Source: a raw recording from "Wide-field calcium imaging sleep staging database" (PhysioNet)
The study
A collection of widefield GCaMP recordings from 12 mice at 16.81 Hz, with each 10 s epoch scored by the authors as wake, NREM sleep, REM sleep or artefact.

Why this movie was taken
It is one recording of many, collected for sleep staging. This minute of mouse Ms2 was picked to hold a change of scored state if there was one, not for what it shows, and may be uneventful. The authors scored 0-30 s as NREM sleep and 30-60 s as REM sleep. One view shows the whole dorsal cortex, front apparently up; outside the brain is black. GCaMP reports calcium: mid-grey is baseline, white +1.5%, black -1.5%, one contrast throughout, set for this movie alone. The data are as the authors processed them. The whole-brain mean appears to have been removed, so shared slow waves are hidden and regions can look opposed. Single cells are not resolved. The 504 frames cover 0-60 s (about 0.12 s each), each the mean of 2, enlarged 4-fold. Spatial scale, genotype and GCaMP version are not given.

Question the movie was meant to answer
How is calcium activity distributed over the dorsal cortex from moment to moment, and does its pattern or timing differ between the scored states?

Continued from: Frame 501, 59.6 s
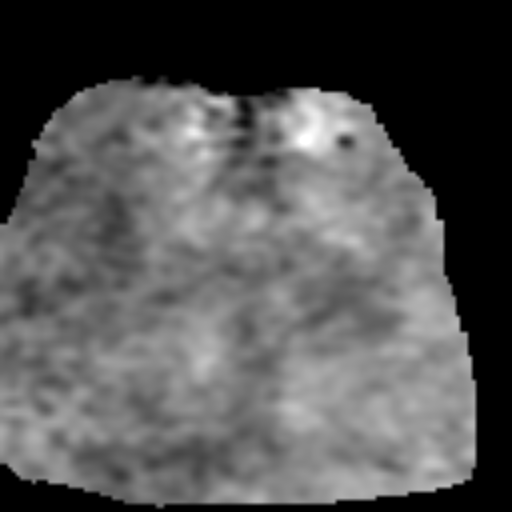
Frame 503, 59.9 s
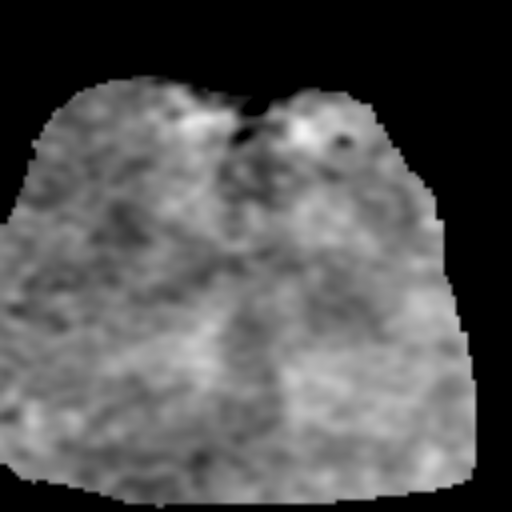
The cortex does not visibly change state in the last fraction of a second: posterior cortex stays mildly high, the sensorimotor deficits are weak and the frontal poles remain active, still in scored REM sleep. The retrosplenial or medial visual areas look brighter and the sensorimotor deficits deeper at about 59.7-59.8 s, but both have reversed by 59.9 s, an excursion no larger than the flicker present in both scored states. It does not show a further posterior pulse or renewed firing. Beneath it, the third posterior episode has nearly run down, with the initially low hemisphere's medial posterior area at about +0.3 to +0.5%, its weakest since REM began to build.

Posterior and frontal-pole activity still overlap, consistent with partly independent drives. The dark frontal midline changes shape at each step, so sinus signal or movement may contribute to the neighbouring poles. Low contrast within a REM-scored epoch shows that the regional pattern fluctuates within the state; whether the mouse is about to leave REM sleep cannot be told from these frames.

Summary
The sleeping cortex works here as large paired regional networks whose relative calcium rises and falls over seconds, probably through callosal links and shared thalamic and neuromodulatory input. In scored NREM sleep (0-30 s), sensorimotor cortex is moderately low on both sides from the start, usually deeper in one hemisphere. The relative highs shift among anterolateral and frontal motor (7.6, 12 s), medial (9.5, 15, 28 s) and posterior (16-25 s) areas.

Within about a second of scored REM sleep, paired retrosplenial or medial visual areas begin to rise (30.5 s) and sensorimotor cortex falls. The opposition builds slowly, jumps at 37.1 s and fades from 39 to 42 s. Posterior cortex strengthens again at about 45-51.5 and 56-58.5 s, and stays above its NREM level between these episodes. The two sensorimotor areas separate at about 44 s: one recovers while the other stays low. Medial frontal motor cortex rises at about 51.5-54 s and the frontal poles from 57.8 s. Areas brighten and fade in place. Pontine or cholinergic drive could cause the episodes, but this movie does not measure it.

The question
Largely yes for distribution. The mean posterior-minus-sensorimotor difference is about 0.4-0.65% in each NREM 10 s epoch, and 1.75, 1.6 and 1.2% in the three REM epochs. The layout is not REM-specific, and about a third of REM frames lie within the NREM range. Another recording of this mouse, with the same scored change, shows the same posterior rise near 31 s; a second mouse shows a similar REM pattern, while a third gains contrast with a different layout. This makes drift an unlikely sole cause. Other work describes high occipital and low sensorimotor activity in REM, appearing intermittently in NREM and more often before the transition (PMC9653484). Timing is less clear. Strong multi-second posterior episodes occur only in REM here, but many fast swings, including that at 18.1 s, reverse within one frame (0.12 s), too quickly to read as GCaMP signals of firing. No slow wave or travelling front could be shown, and mean removal hides shared ones. Blood volume remains a possible contributor.

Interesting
1. Posterior peaks in REM favour one hemisphere, also in the second recording of this mouse, whereas the deeper sensorimotor deficit changes sides, most clearly at 44 s, and then stays there. Local excitability may differ between hemispheres despite callosal coupling. I am fairly sure of the pattern, but uneven expression or optics could bias the posterior side. Test it across many bouts and mice, with baseline-fluorescence maps and bilateral electrodes.

2. Posterior activity in REM waxes and wanes around a raised level, with peaks near 38.7, 50.4 and 57.1 s. Clusters of pontine waves could drive this, since occipital activity follows them in other mice (PMC9653484). The uneven spacing, about 12 and 7 s, shows no fixed rhythm, and confidence in the cause is low. Record pontine potentials and eye movements, with an acetylcholine sensor and a haemodynamic control such as reflectance imaging or GFP mice.

3. Frontal motor cortex falls as posterior cortex rises (45, 57 s), yet the frontal poles can be high while posterior cortex is still active (58 s). Partly independent drives, perhaps linked to twitches, could explain this. Confidence is low to moderate because sinus signal and movement may contribute. Test it with whisker and limb EMG, motion-corrected data without mean removal, and thalamic silencing.

